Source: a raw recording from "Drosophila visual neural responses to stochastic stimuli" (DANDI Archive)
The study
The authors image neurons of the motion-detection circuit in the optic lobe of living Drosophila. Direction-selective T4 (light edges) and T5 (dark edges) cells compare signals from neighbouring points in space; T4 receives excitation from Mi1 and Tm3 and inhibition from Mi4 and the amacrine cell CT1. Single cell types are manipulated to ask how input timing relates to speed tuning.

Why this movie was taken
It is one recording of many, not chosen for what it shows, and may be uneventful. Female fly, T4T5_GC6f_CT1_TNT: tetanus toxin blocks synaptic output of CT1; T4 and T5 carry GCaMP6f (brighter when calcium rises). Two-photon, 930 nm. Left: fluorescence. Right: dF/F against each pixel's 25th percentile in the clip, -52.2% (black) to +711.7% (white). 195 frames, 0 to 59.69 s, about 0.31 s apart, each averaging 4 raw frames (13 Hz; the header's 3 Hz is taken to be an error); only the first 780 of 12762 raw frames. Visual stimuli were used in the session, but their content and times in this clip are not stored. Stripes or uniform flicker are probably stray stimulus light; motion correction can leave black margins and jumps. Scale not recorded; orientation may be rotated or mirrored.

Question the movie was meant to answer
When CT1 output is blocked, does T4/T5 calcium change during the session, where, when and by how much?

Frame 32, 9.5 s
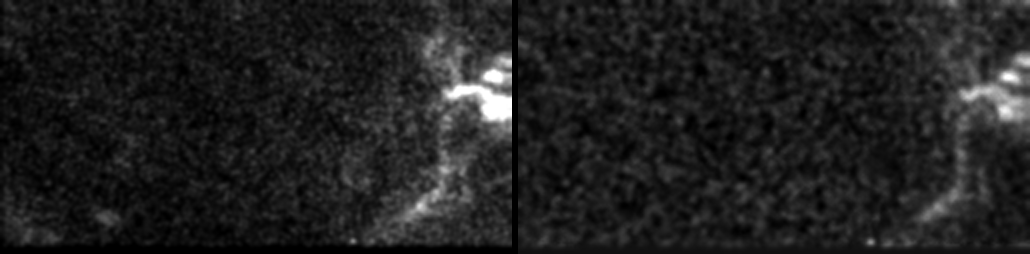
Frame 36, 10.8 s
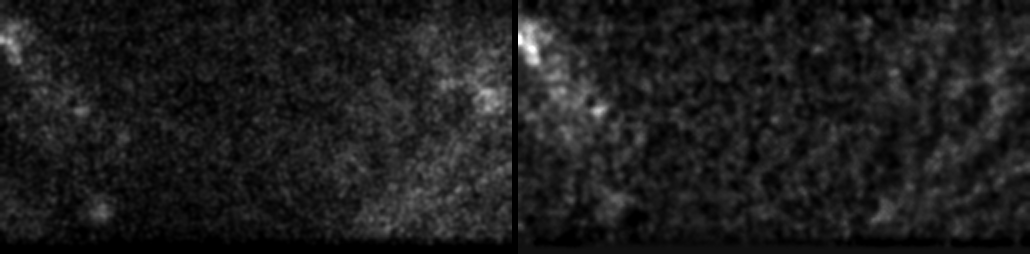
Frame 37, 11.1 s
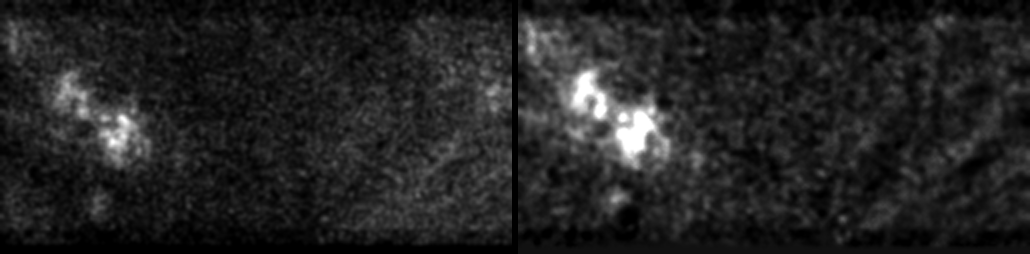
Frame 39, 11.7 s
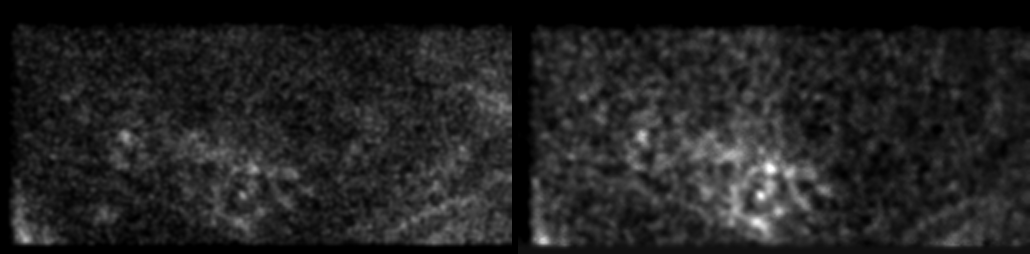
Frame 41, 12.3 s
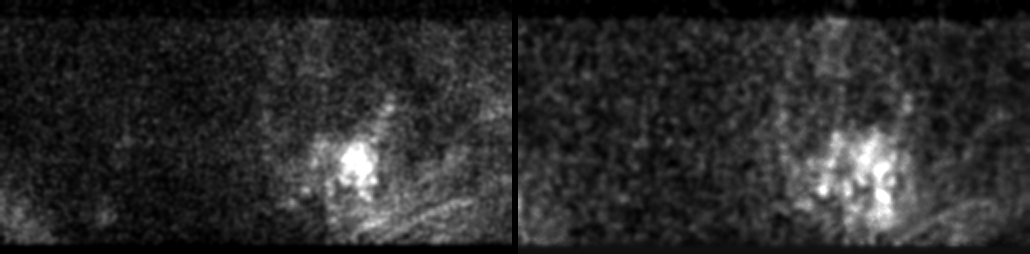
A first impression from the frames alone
Opposite sweep directions use adjacent rows, so direction selectivity appears to persist with CT1 output blocked. Frames: the clusters at 11.1 s and 59.7 s lie on one row. The chains at 35.4 and 35.7 s lie on a parallel row displaced across the strip, and the order of recruitment is reversed. The isolated spot moves far less than the offset between rows. Established: T4/T5 axons with the same preferred direction share a lobula plate layer. Inference: these are two opposed layers, each driven by its own direction, so losing CT1 release has not abolished selectivity. Toxin expression and effectiveness in this fly are not shown.

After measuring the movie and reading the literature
Opposite motion directions light adjacent T4/T5 layers
In one of three flies labelled as having the amacrine cell CT1 silenced, activity sweeping one way lights one row of motion-cell terminals and activity sweeping back lights the row beside it, as also seen in a control fly; whether CT1 was really silenced is not shown.

T4 and T5 axons sort by preferred direction into lobula-plate layers (established). The first reader proposed that this movie shows two such layers, each driven by its own direction, so that selectivity survives loss of CT1 release. The layers are well supported in this fly; the loss of CT1 release is untested, because nothing here shows that the toxin reached or silenced CT1.

Five calcium waves cross the field, 1, 2 and 5 one way and 3 and 4 back. Reversed order alone would prove nothing, since any retinotopic cell would follow a moving edge. What matters is that different pixels are used. Waves 1 and 3 separate at 12 of 15 positions along the strip, usually by 20-28 half-size pixels; two positions do not separate and one is reversed. The tracked spot moves no more than 5.5.

The rows were then defined from waves 1 and 3 only and tested on the rest. Wave 5 on the left favours row 1 by 36.8 quiet standard deviations, wave 2 on the right by 26.7, and wave 4 favours row 3 by 5.5 and 9.4. Wave 2 is silent on the left, so its row there is unknown. Selectivity is partial: null responses are about a third of preferred ones overall, and one corner answers both directions.

Processing is an unlikely cause. Separation remains at 11 of 15 positions without realignment, and with averages in place of maxima; four-frame averaging blurs time but cannot move a row. The clip is an excerpt that cuts wave 5 and gives one full pair per polarity, so trial-to-trial repeatability is unknown. A small focus change during wave 1 cannot be excluded (structural match 0.79 against 0.84-0.90 when quiet), but waves 2 and 5 agree with it.

Other movies set the scope. All three flies without CT1 toxin show the same adjacent rows (8 of 9, 11 of 12 and 10 of 10 responsive positions). Neither of the other CT1-toxin flies does; they are unsteady or differently placed, so they neither confirm nor refute. The claim therefore covers 1 of 3 CT1-toxin flies. Shared event times suggest a common probe, and background steps suggest alternating light and dark edges, both inferred.

The nearest opened paper, PMC5047565, already shows direction-specific sublayers in normal flies. PMC13211874 discusses several inhibitory routes, so one may be dispensable. The source paper could not be read. What remains new is one example in a CT1-toxin-labelled fly: real, expected and of low interest.

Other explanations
1. Retinotopic sweep of non-selective cells: explains the reversed order but predicts the same pixels both ways; 12 of 15 positions and the held-out sweeps disagree. About 4% for the rows, plausible for the two-way corner.
2. In-plane motion or motion correction: spot at most 5.5 px against 20-28 px; 11 of 15 positions separate even without realignment. About 2%.
3. Focus shift: quiet-epoch structure 0.92-0.94, but the unresponsive right side matches at only 0.79 in frames 36-38, against 0.84-0.90 in quiet windows and 0.86 in sweep 3. A small focus change in sweep 1 is possible; sweeps 2 and 5 nevertheless use row 1. About 5%.
4. Toxin absent or ineffective in CT1, so an ordinary fly: predicts the same picture; perhaps 20-30%, not measurable here.
5. CT1 block weakens but does not abolish selectivity: null/preferred 0.32/0.32 here; control 0.07/0.27; Mi1-Slo 0.12/0.29 and 0.31/0.24; other CT1-TNT 0.58/0.17 and 0.85/0.32. The trend points that way, but movement, plane and noise differ, so it cannot be tested.

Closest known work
PMC5047565 (opened in part) is the nearest: GCaMP5 in T4/T5 terminals of the lobula plate; motion in the four cardinal directions activates specific sublayers. Same: direction sorted by layer. Differs: gratings, no CT1 block. Left as new: only that one CT1-TNT-labelled fly shows this layout.
PMC13211874 (opened in part): discusses suggested null-direction suppression by Mi4/C3 in the ON pathway or CT1 in both, alongside indirect inhibition via C2, as a degenerate system; CT1 not blocked in the passages read.
PMC8371135 (opened in part): CT1 and Tm9 give ON information to T5; no CT1 block found in the passages read.
PMC5582866 (abstract only): all T4/T5 subtypes combine preferred-direction enhancement with null-direction suppression, so partial selectivity could survive loss of inhibition.
PMC12548851 (reference-list passages only): cites Braun, Borst and Meier 2023, 'Disynaptic inhibition shapes tuning of OFF-motion detectors in Drosophila', which was not opened.

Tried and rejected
Comparing selectivity between genotypes by the fraction of pixels with |index|>0.5 (0.49 main, 0.69 control, 0.46 and 0.59 Mi1-Slo, 0.68 and 0.50 other CT1-TNT) or by null/preferred ratio: noise, plane and movement dominate. Sweep timing regression in other2 and other3: few pixels or corrupted by motion; other3 also contains a half-blank frame near sweep 3. A first, coarser peak count in the controls gave outliers, such as other4 at y=25, 35 and 75, and inconsistent peaks in other6; it took unresponsive bins and unsmoothed maxima. Requiring a response 1.5 times the quiet window gave the counts reported; that threshold was chosen after seeing the first result. Literature: no readable CT1-block study found.

